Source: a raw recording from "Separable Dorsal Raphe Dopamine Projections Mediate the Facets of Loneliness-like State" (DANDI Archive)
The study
The authors ask how dorsal raphe dopamine input and social isolation affect the way central amygdala neurons represent social and non-social stimuli. Freely moving DAT-Cre mice explore a three-chamber arena for 5 min, then for 10 min with an unfamiliar juvenile mouse under one cup and a new object under another. Sessions are group-housed, with or without red light on dopamine axons in the amygdala, or after 24 h of isolation.

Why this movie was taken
It is one of many sessions, not chosen for its content. Male C399 (intermediate rank), isolated 24 h; dopamine neurons express ChrimsonR, but the red light is off. Central amygdala neurons express GCaMP7f (brighter when active), filmed by one-photon miniature microscope through a GRIN lens. Left: spatially filtered fluorescence. Right: same field, each pixel minus its 25th percentile in this clip. The outer ring is the lens rim, which can flicker with motion; dark halos round active cells come from the filter. The authors band-pass filtered and motion-corrected the movie. Six raw frames are averaged per frame (0.3 s), so faster changes are blurred. The 59.7 s excerpt starts 6.7 min into 16 min, by protocol with juvenile and object present; approach times are not given. Scale not recorded.

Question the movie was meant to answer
Which central amygdala neurons, if any, change activity while an isolated mouse can explore a juvenile and an object, and when?

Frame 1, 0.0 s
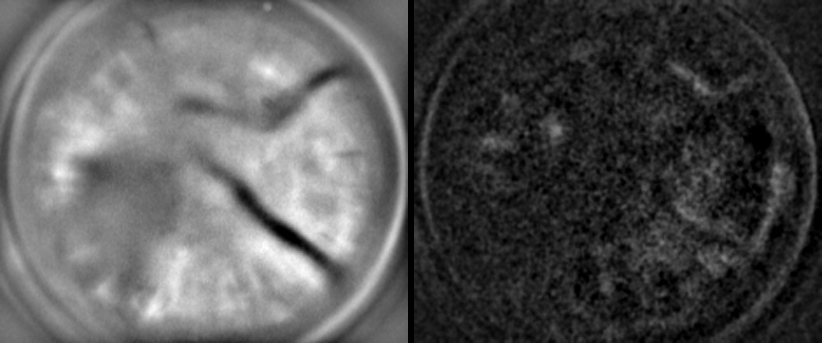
The central amygdala is a mostly GABAergic nucleus whose neurons inhibit one another and project to brainstem and forebrain targets that shape approach, avoidance and arousal. Dorsal raphe dopamine axons end here, and in earlier work a day of isolation strengthened excitatory input onto those dopamine neurons and they promoted social seeking. With the red light off, any dopamine acting now is the mouse's own, so the session asks how these neurons behave after isolation while a juvenile and an object are available. When a neuron fires, calcium enters through voltage-gated channels and GCaMP7f brightens, then dims as calcium is cleared.

At this moment the population looks fairly quiet. Two compact, soma-like spots stand modestly above their own baseline in the tissue across the field from the large vessels, so a few neurons are probably active or still clearing calcium. Blood absorbs light, which makes the branching vessels dark. The tissue between them glows faintly and diffusely, which could be out-of-focus cells and neuropil. The streak by the upper vessel and the arc inside the lens rim follow fixed edges, so slight brain motion explains them better than firing. One frame cannot link any of this to the juvenile or the object.

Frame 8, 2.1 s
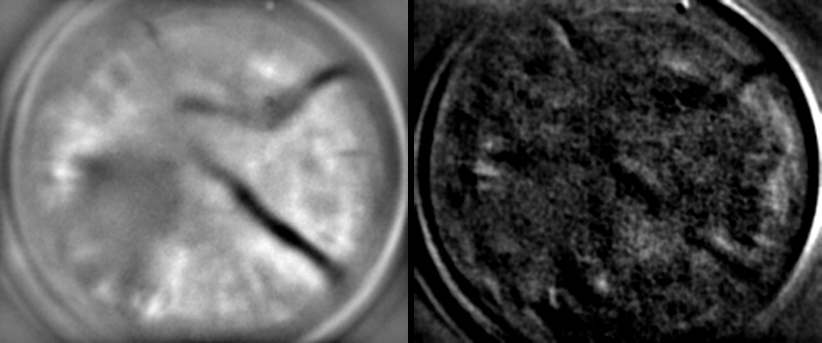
One neuron may be starting to come down from earlier firing while its neighbour gains signal. The more central of the two soma-like spots brightens slightly to 0.6 s, then dims by about a third by 1.8 s while staying in place. That pace fits calcium being pumped out and released from GCaMP7f after spiking slows; its further loss at 2.1 s comes with movement and is probably displacement. The neighbour roughly doubles between 0.6 and 1.8 s, probably through new spiking, but breaks into stripes at 2.1 s, so whether it is still active then is unclear. A small spot near the lower margin also strengthens by 0.9 s and persists, perhaps another neuron starting to fire.

The abrupt change at 2.1 s is most likely the brain shifting against the lens, perhaps as the mouse moves its head: the rim and vessels gain paired bright and dark edges together. It is not a population burst, and by itself does not indicate an approach to either cup.

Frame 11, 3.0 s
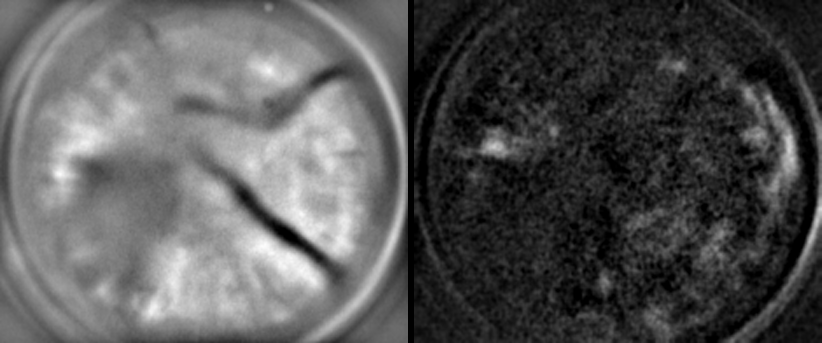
The neuron that broke into stripes is now probably firing more: as the brain settles back, its signal gathers into one compact, soma-like spot that brightens stepwise from 2.4 to 3.0 s, well above its level before the shift, while the rim and vessel edges weaken. Motion recovery should dim false edges rather than build up a cell body, so calcium is probably elevated in this cell, although some of the gain may be the cell returning to register. Its more central neighbour recovers to about its earlier level, so it is still active or still clearing calcium.

Near the opposite margin, a small patch emerges just inside the arc by 2.7 to 3.0 s and could be another neuron starting to fire. The arc itself sharpens but follows the lens edge, so residual shift remains likelier than firing. The broader glow around the lower vessel could be neuropil or out-of-focus cells. Activity thus appears sparse, with no sign of a population-wide response.

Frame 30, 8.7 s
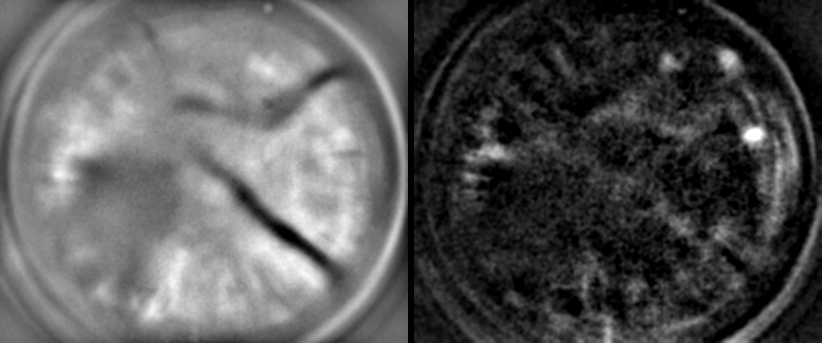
The patch just inside the arc now behaves like a neuron firing in two bouts. It condenses into a compact, soma-like spot by 3.9 s, brightens to 4.8 s, loses about a third by 6.9 s, then is brighter again by 7.8 s and stays high at 8.7 s without moving. The dimming fits calcium clearance between spike bursts, and the second rise implies renewed drive or release from local inhibition. The adjacent arc does not rise and fall with it, which argues against motion.

Three more cells come on close to that second rise. One in the tissue beyond the upper vessel climbs from 7.2 s, peaks by 7.5 to 7.8 s and is already easing at 8.7 s. One nearer the margin builds steadily from 7.5 to 8.4 s and holds, and a weak spot near the lower margin rises from 7.5 s. They lie far apart and keep their places, so near-coincident starts could reflect shared input or chance. The neuron across the field stays elevated, with stripes returning during motion.

Both vessels darken briefly around 6.0 s, perhaps from a focus or blood-volume change, so the dimming then is less certain. Activity remains sparse; without behaviour, its trigger is unknown.

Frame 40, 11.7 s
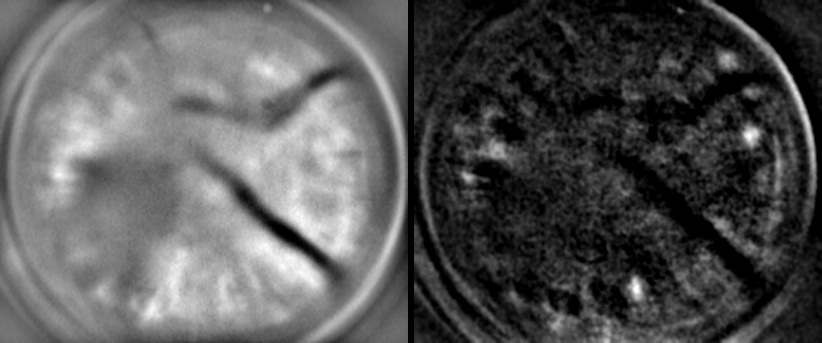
Some active neurons ease off while others build. The cell just inside the arc holds its second bout through 11.1 s, then slips slightly at 11.7 s. The neuron nearer the margin peaks at about 9.0 to 9.6 s and has lost about a third by 11.7 s, and the cell beyond the upper vessel is down to about half its peak by 10.5 s. Meanwhile the weak spot near the lower margin, level to 9.9 s, strengthens about threefold by 11.7 s into a clear soma-like source, which suggests recruited firing. Two of the decliners start down before this climb, so separate inputs explain the change more easily than inhibition from the newly strong cell.

A streak beside the lower vessel brightens from 10.5 s, peaks at 11.1 s while the rim is calm and partly persists at 11.7 s. It lies along the vessel wall, but a neuron there is likelier than displacement. Both vessels darken again at 11.7 s, so focus or blood volume may contribute to the arc cell's slip, though not readily to the other cell's simultaneous rise. The signal across the field remains striped, with a spot at its marginal edge coming on from 11.4 s.

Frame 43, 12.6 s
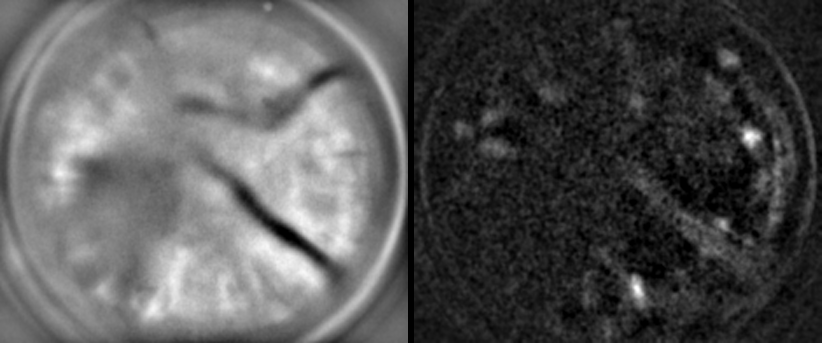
The cell just inside the arc and the one near the lower margin are now active together. Both stay compact and bright as the rim and vessel edges weaken, and the arc cell regains a little brightness from 12.0 s, so its slip at 11.7 s was probably partly optical. Overlapping drive fits these two better than one silencing the other. The neuron nearer the margin is still at about half its peak, either clearing calcium or spiking weakly.

Across the field, the striped signal resolves into about three dim, soma-like patches that hold to 12.6 s. The most marginal of them came on within about a second and stays up in the calm frames, so this is more likely a small cluster of weakly active cells than one neuron.

Beside the lower vessel, the streak shrinks to a small spot that persists, which supports a neuron there. The vessel itself goes from dark to slightly bright within 0.9 s as the rim settles, which suggests a focus shift more than a blood-volume change and could still distort that cell's signal.

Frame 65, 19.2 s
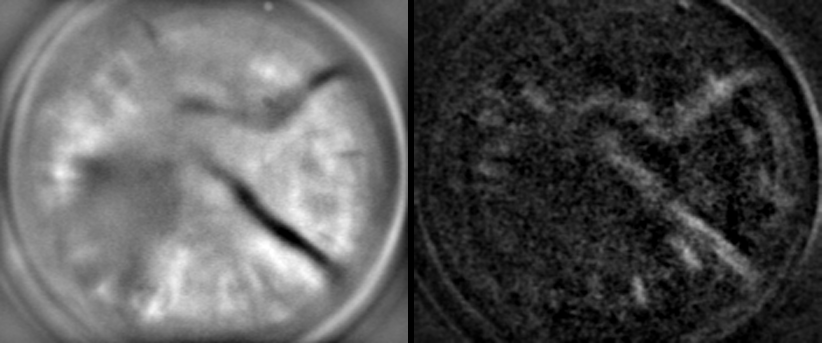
The cells active together at 12.6 s wind down slowly, and other neurons come on briefly. The arc cell fades in place from about 13.5 s but is still at roughly a third of its level at 19.2 s, and the lower-margin cell falls to about half. Declines this long are slow for GCaMP7f clearance alone, so firing probably tapered off rather than stopping abruptly. A close neighbour of the lower-margin cell rises at 13.2 to 13.8 s and is nearly gone by 18.0 s, perhaps sharing its input.

The cell beside the lower vessel swells to soma size at 13.8 s with the rim later quiet, and is lost by about 17.4 s. Across the field, an elongated patch rises at the same time and has halved by 15.0 s. Between the vessels' inner ends, one small spot fires at 14.1 to 14.7 s and another, nearer the upper vessel, at 15.0 s and again at about 17 s. A separate cell on the lower vessel's opposite side builds from about 14.5 s to a peak at 17.4 to 18.0 s, when the vessel signal is low, which supports real firing.

Both vessels become less dark at about 16.8 and 19.2 s, through a focus or blood-volume change rather than neuronal activity. Recruitment remains sparse and staggered, without an identifiable trigger.

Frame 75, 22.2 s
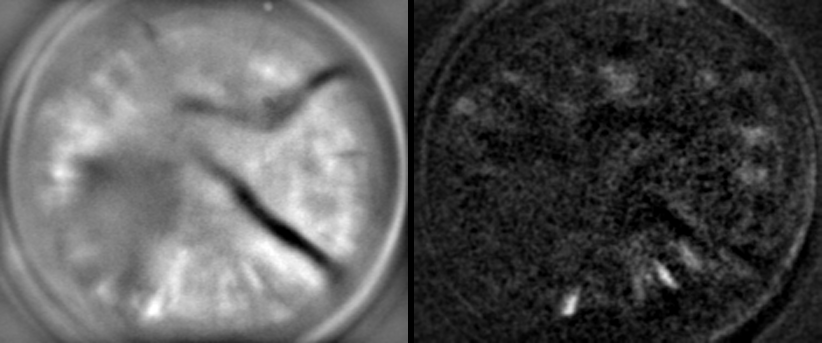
Recruitment widens over these 3 s: several neurons near the lower margin and between the two vessels become active together, though each starts at its own time. The strongest, at the lower margin, is barely detectable at 19.8 s, then climbs stepwise to 22.2 s. Such a rise suggests continued spiking, with calcium entering faster than it is cleared. A second cell, between the lower vessel and that margin, creeps up from 19.2 s and steepens at 20.7 s, while two already visible neighbours persist weakly.

Across the lower vessel, the arc cell stays weakly elevated with a brief rise at 21.0 s, and a rounded cell close to it becomes distinct at 21.3 s; both remain at 22.2 s. Motion is strong at 21.3 to 21.6 s, but these cells outlast it, and the vessel darkens as the lower-margin pair reaches its brightest here, so displacement or overall brightening is unlikely. Shared excitatory input or disinhibition could produce this overlap. A small spot near the upper vessel's inner end rises from 19.2 s, peaks at 20.7 s and has halved by 22.2 s, as after a short burst. Most of the field stays quiet.

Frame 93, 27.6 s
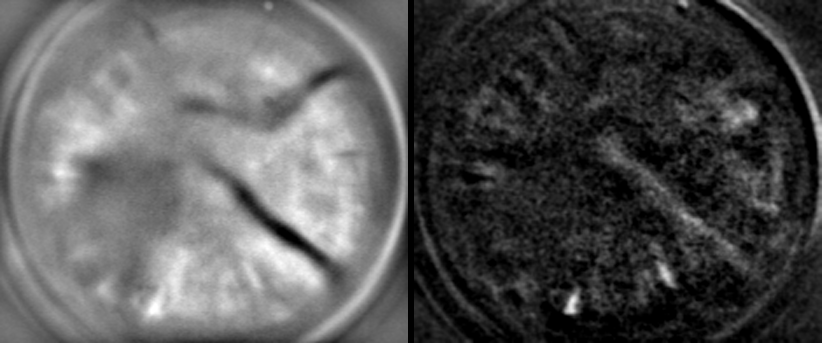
Two neurons now sustain their activity while others join and leave around them. The lower-margin cell and its partner toward the lower vessel peak at about 23 s and stay bright for all 5.4 s. That outlasts what one brief burst should leave in GCaMP7f, so both probably keep spiking, perhaps under continuing excitatory drive. Their weaker neighbours subside by 27.6 s.

Between the vessels, the two rounded cells lose definition, the upper one first. A broader patch near the upper vessel's outer end builds from about 23 s and climbs to 27.3 s, becoming brightest on its marginal side. It rises both while the vessels are dark and after the lower one brightens, so calcium entry explains it better than a focus change, though it may hold more than one cell. A small elongated source nearer the margin switches on between 24.6 and 25.5 s, then loses about a third by 27.6 s without moving; a fast rise and slow fall like this fit a neuron firing a burst.

Across the field, about four spots stand out between 23.4 and 24.9 s, one of them sharply at 23.7 s with the rim calm, then fade, supporting a cluster of separate, briefly active neurons. The stripes there at 27.6 s and the lower vessel's brightening are probably displacement and a focus or blood-volume change.

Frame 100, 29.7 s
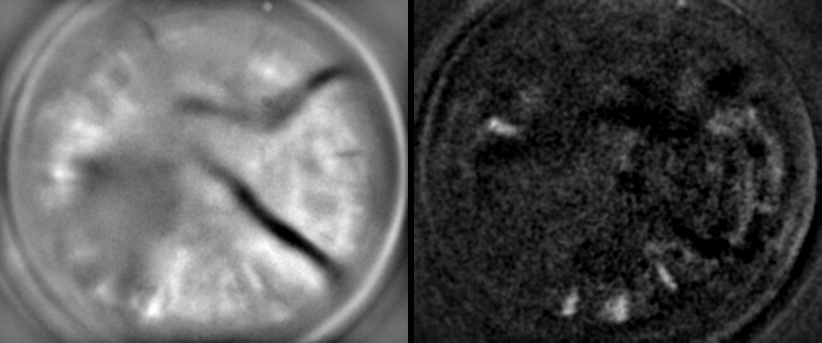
A neuron at the lower margin, between the two sustained cells, now fires; its position suggests it is the one that was briefly active there at 13.8 s. It is faint at 28.8 s, distinct by 29.1 s and stays bright to 29.7 s. It comes up as the rim shift eases and keeps its place, so calcium entry explains it better than motion. The older lower-margin cell loses only about a sixth by 29.7 s and its partner hardly changes, so both probably keep spiking and show little sign of being inhibited by the new burst.

The patch near the upper vessel's outer end fades from about 27.9 s, losing its bright marginal side first, consistent with calcium clearance in one of several cells.

Across the field, a bright elongated spot appears at 29.7 s where a cell fired at 23.7 s. The tissue there hardly shifts in that frame, so renewed firing is likelier than displacement, though one frame cannot show how long it lasts. The small elongated source near the opposite margin keeps fading slowly in place, as calcium is cleared or its spiking tapers; the sharpened arcs beside it fit residual shift.

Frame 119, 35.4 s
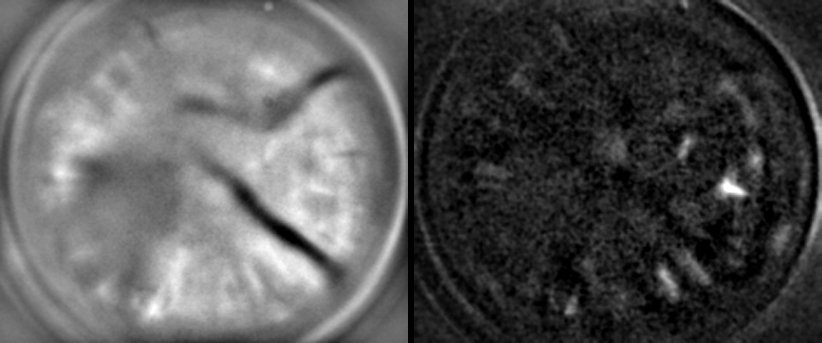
Strong activity now moves into the tissue between the two vessels. A neuron there, toward the margin, is only a faint trace at 32.4 s, is intense by 33.6 s and stays bright to 35.4 s, so it probably fires a dense burst and keeps spiking. Two weaker neighbours, one inward and one nearer the margin, rise from about 33.3 to 33.9 s, peak at 34.5 s and persist more weakly. A further source against the lens margin, near the lower vessel's outer end, rises from 31.8 s to 33.3 s and then fades slowly, so it is probably another neuron. The vessels darken most at 33.3 s but largely recover by 35.4 s while these cells remain, so focus or blood volume alone cannot explain them.

The elongated cell across the field peaks at 30.0 s, holds into the calm rim at 30.6 s and is down to about a third by 33.6 s, a burst followed by calcium clearance. A second cell there comes on at 32.7 s and stays up once the rim settles.

At the lower margin, the newcomer fades by 33.6 s and its older neighbour weakens modestly. The partner holds and is joined by an adjacent cell by 33.6 s. The newcomer's loss brings no rebound in its older neighbour, which weakens the case for inhibition between them.

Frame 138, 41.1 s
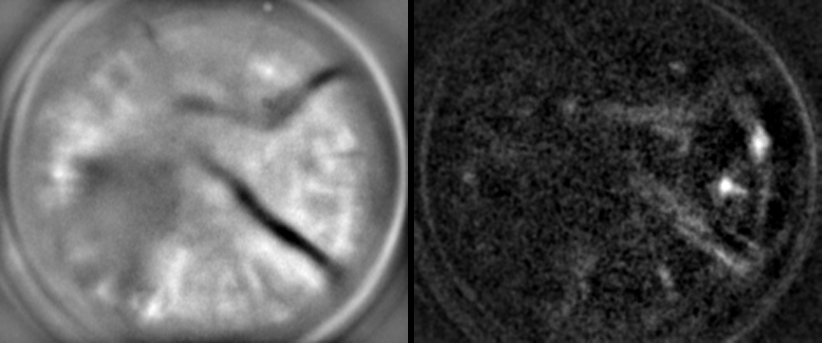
Firing narrows to two strong neurons between the vessels, while much of the activity elsewhere ebbs. The intense cell stays elevated for all 5.7 s: it loses about a third by 38.4 s, then brightens again by 39.3 to 40.2 s. One burst should not last this long in GCaMP7f, so spiking probably continues with renewed drive. The second brightening centres on its inward end while its tail keeps fading, so I may have treated two adjoining cells, or a soma and its process, as one.

From 38.7 s another neuron nearby climbs, becomes intense by 40.2 s and largely holds. It is centred about a soma's width from the weak marginal neighbour seen since 34 s, so it is probably a different cell. It rises even as the lower vessel's signal drops and the rim shifts, which favours calcium entry. Its overlap with the intense cell's second rise fits shared excitation or disinhibition better than mutual suppression. The faint arc beside them is probably a displaced tissue edge.

Two small spots fire shorter bouts: one between the vessels' inner ends peaks at 37.5 s, and the one at the upper vessel's inner end, active at 20.7 s, returns at 39.3 s. The inward neighbour fades by 38.4 s. At the lower margin, the adjacent cell is lost and the long-active partner dwindles, probably losing drive.

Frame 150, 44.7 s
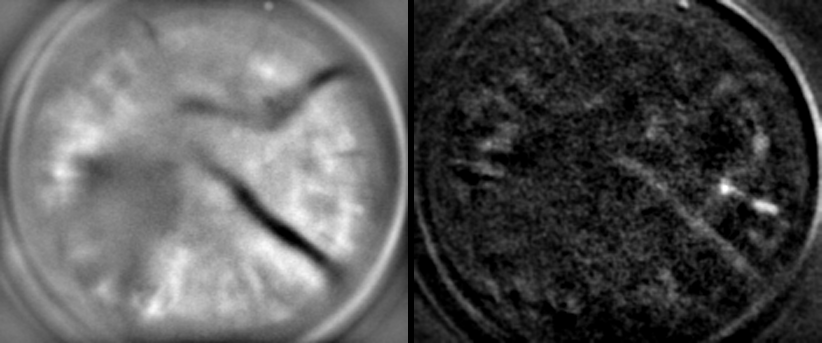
A third neuron between the vessels fires as the one that peaked at 40.2 s runs down. It is elongated, lies between the intense cell and the margin, and matches the place and shape of the source that fired at 25.5 s, so it is probably the same cell recruited again. It is first distinct at 43.5 s, strong by 44.1 s and still bright at 44.7 s. It rises while the rim is fairly calm, so calcium entry from a fresh burst is likelier than the larger shift at 44.7 s.

The neuron that peaked at 40.2 s dims gradually from about 41 s, probably through tapering spiking. Its decline starts before the elongated cell appears, so inhibition from that cell is unlikely to have begun it. The intense cell stays active, slightly weaker. By 44.1 s its tail faintly bridges to the elongated cell, perhaps as a process, but their different time courses favour two neurons.

Across the field, a patch gathers from about 42 s into a soma-like spot by 43.5 to 44.1 s, suggesting renewed activity there, before motion breaks it into stripes. The lower-margin partner keeps dwindling but is not lost; motion blurs it at 44.7 s.

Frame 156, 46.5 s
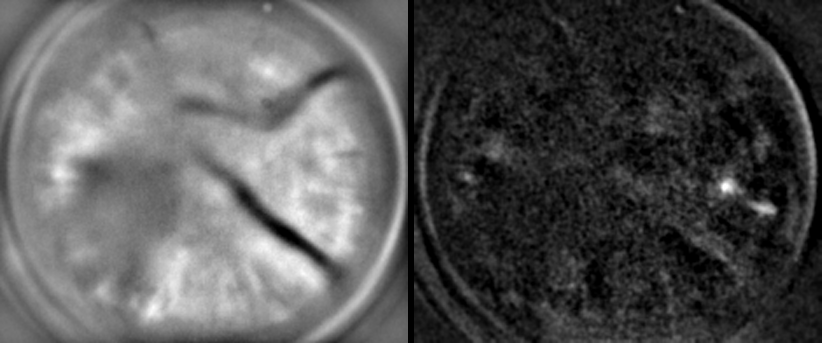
The two strong neurons between the vessels now hold rather than recruit strong partners. The intense cell stays bright and compact throughout these 1.8 s, so it probably keeps spiking. The elongated cell stays strong to about 45.6 s, then dims modestly by 46.5 s, consistent with its burst tapering while GCaMP7f still reports leftover calcium; the larger rim shift at 46.5 s could account for part of that last drop. The elongated cell weakens while its neighbour does not, which adds some support for two neurons under separate drive, even though a faint bridge still runs between them.

The neuron that peaked at 40.2 s keeps fading, to about a third of its peak by 46.5 s, as expected if its spiking has nearly stopped. A faint spot inward of them, near the upper vessel, holds weakly throughout. The lower vessel brightens from 45.6 to 46.2 s and then drops back, a focus or blood-volume change that the active cells do not follow.

Across the field, stripes give way to a small spot and a diffuse patch at 46.5 s, so a weakly active cell may be there, but one frame during motion leaves that open.

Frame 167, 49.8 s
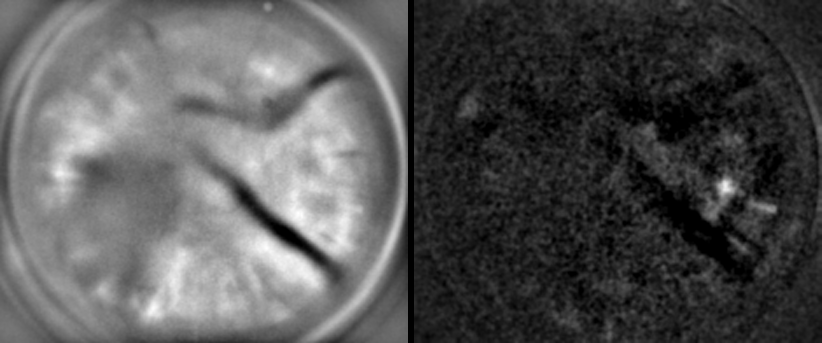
The intense neuron between the vessels keeps firing while its elongated neighbour runs down. Its signal dips to about 47.7–48.0 s, then recovers by 49.2 s and holds, which suggests continued spiking, although the dip coincides with a strong rim shift. The elongated cell stays in place but is thinner and weaker by 49.8 s, as expected if spiking has slowed and calcium is being cleared. Their bridge disappears at 49.8 s while both remain, which weakens the idea of a lasting link between them.

The faint spot inward of these cells, near the upper vessel, strengthens from 47.1 s, peaks near 48.3 s and persists to 49.2 s as the rim settles. It sits where a spot fired at about 17 s, so it is probably the same neuron, now building up more gradually. A patch between the intense cell and the lower vessel is faint from about 48.0 s and clearer at 49.8 s; the vessel's darkening makes it provisional, since the filter can brighten tissue beside it.

Across the field, the spot and diffuse patch left open at 46.5 s largely wax and wane with the rim shift, favouring displacement over firing.

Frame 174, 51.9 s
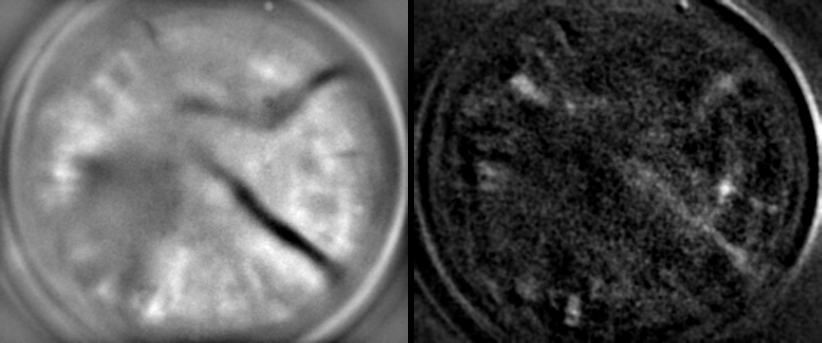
Two more neurons probably start firing, one at the lower margin and one just beyond the upper vessel's inner end, while the long-active cell between the vessels keeps going. Both are distinct by 51.0 to 51.3 s, when the rim is calm, so calcium entry explains them better than displacement. The lower-margin cell is weak but still gaining at 51.9 s. The other peaks at about 51.6 s and has barely begun to fade; it sits where a spot fired at 20.7 and 39.3 s, so one neuron probably returns there in short, separate bouts. The two rise nearly together but far apart, which could reflect shared input or coincidence.

The intense cell stays compact and only slightly weaker, so spiking probably continues. Its elongated neighbour thins into faint fragments, consistent with calcium clearing as firing stops. The provisional patch beside the intense cell persists to 51.3 s but is nearly lost as the lower vessel goes from dark to bright, so a focus or filter effect remains possible.

Across the field, a brighter patch appears at 51.6 to 51.9 s with the strong rim shift; it and the brightening along the upper vessel's outer end need to outlast that motion before either counts as firing.

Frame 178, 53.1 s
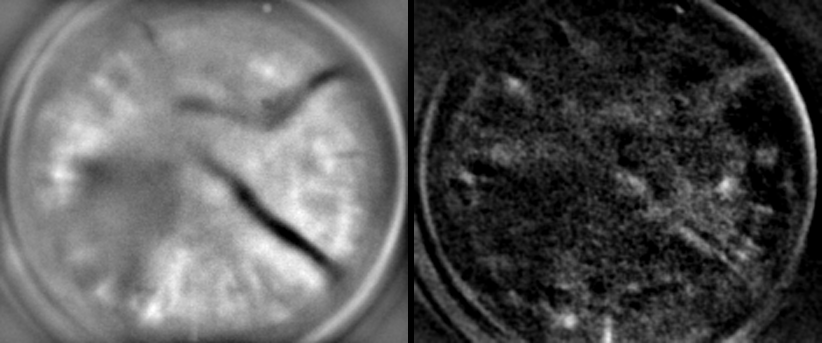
A neuron across the field probably did fire: the patch left open at 51.9 s stays compact and bright through 52.5 s, when the rim is calmer, then dims by 53.1 s. Its spiking was therefore probably brief, with calcium now clearing, although renewed motion could add to the last step.

The intense cell between the vessels keeps its place and most of its signal as the rim shift reverses direction, so continued spiking still fits. The lower-margin cell peaks at about 52.2 s and fades at its own place by 52.8 s, so its bout was short. A compact spot then stands closer to the margin, and beside it a narrow streak emerges from 52.2 s and is strong by 53.1 s. Either could be an active cell or process, but both lie at the field's edge, where the rim shift near 48 s also raised bright patches, so they stay provisional.

The signal along the upper vessel's outer end changes orientation with the shift, favouring displacement over firing. The rounded patch nearer the margin and the spot by the lower vessel's inner end strengthen as motion returns and need to persist.

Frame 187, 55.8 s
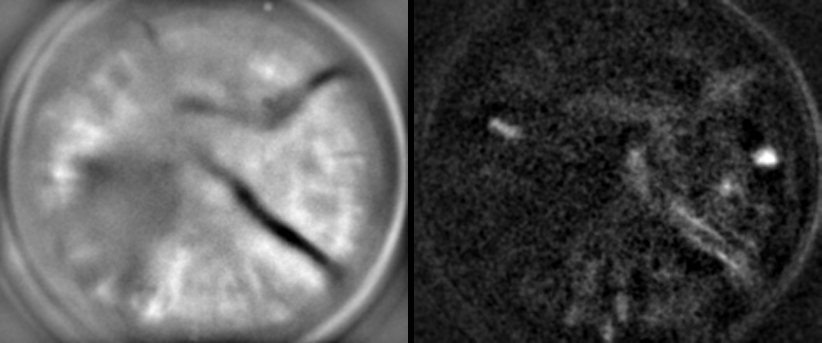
Two widely separated neurons fire strongly almost together, then follow different courses. The rounded patch nearer the margin, left open at 53.1 s, becomes intense by 54.0 s while the rim is calmer and stays compact to 55.8 s, so it is a firing neuron that probably keeps spiking. Across the field, an elongated cell shows at 53.4 s, is bright by 54.0 s, then fades in place, consistent with a shorter burst and calcium clearance. It matches the cell that fired there at 23.7 and 30.0 s, so this is probably its third bout, and it lies apart from the cell that fired at 52.5 s, which fades to a trace. The paired onset could reflect shared input or coincidence; the different durations suggest at least partly separate drive.

The long-active cell between the vessels persists but weakens, and the lower-margin signal largely subsides. The streak beside it weakens and gains a neighbouring fragment, so it stays provisional.

The lower vessel and its walls brighten from 54.6 s, through displacement or a focus or blood-volume change rather than firing. A small spot near its inner end, where a neuron fired at 37.5 s, also peaks at 55.2 s, but with the vessel this bright a new burst is uncertain.

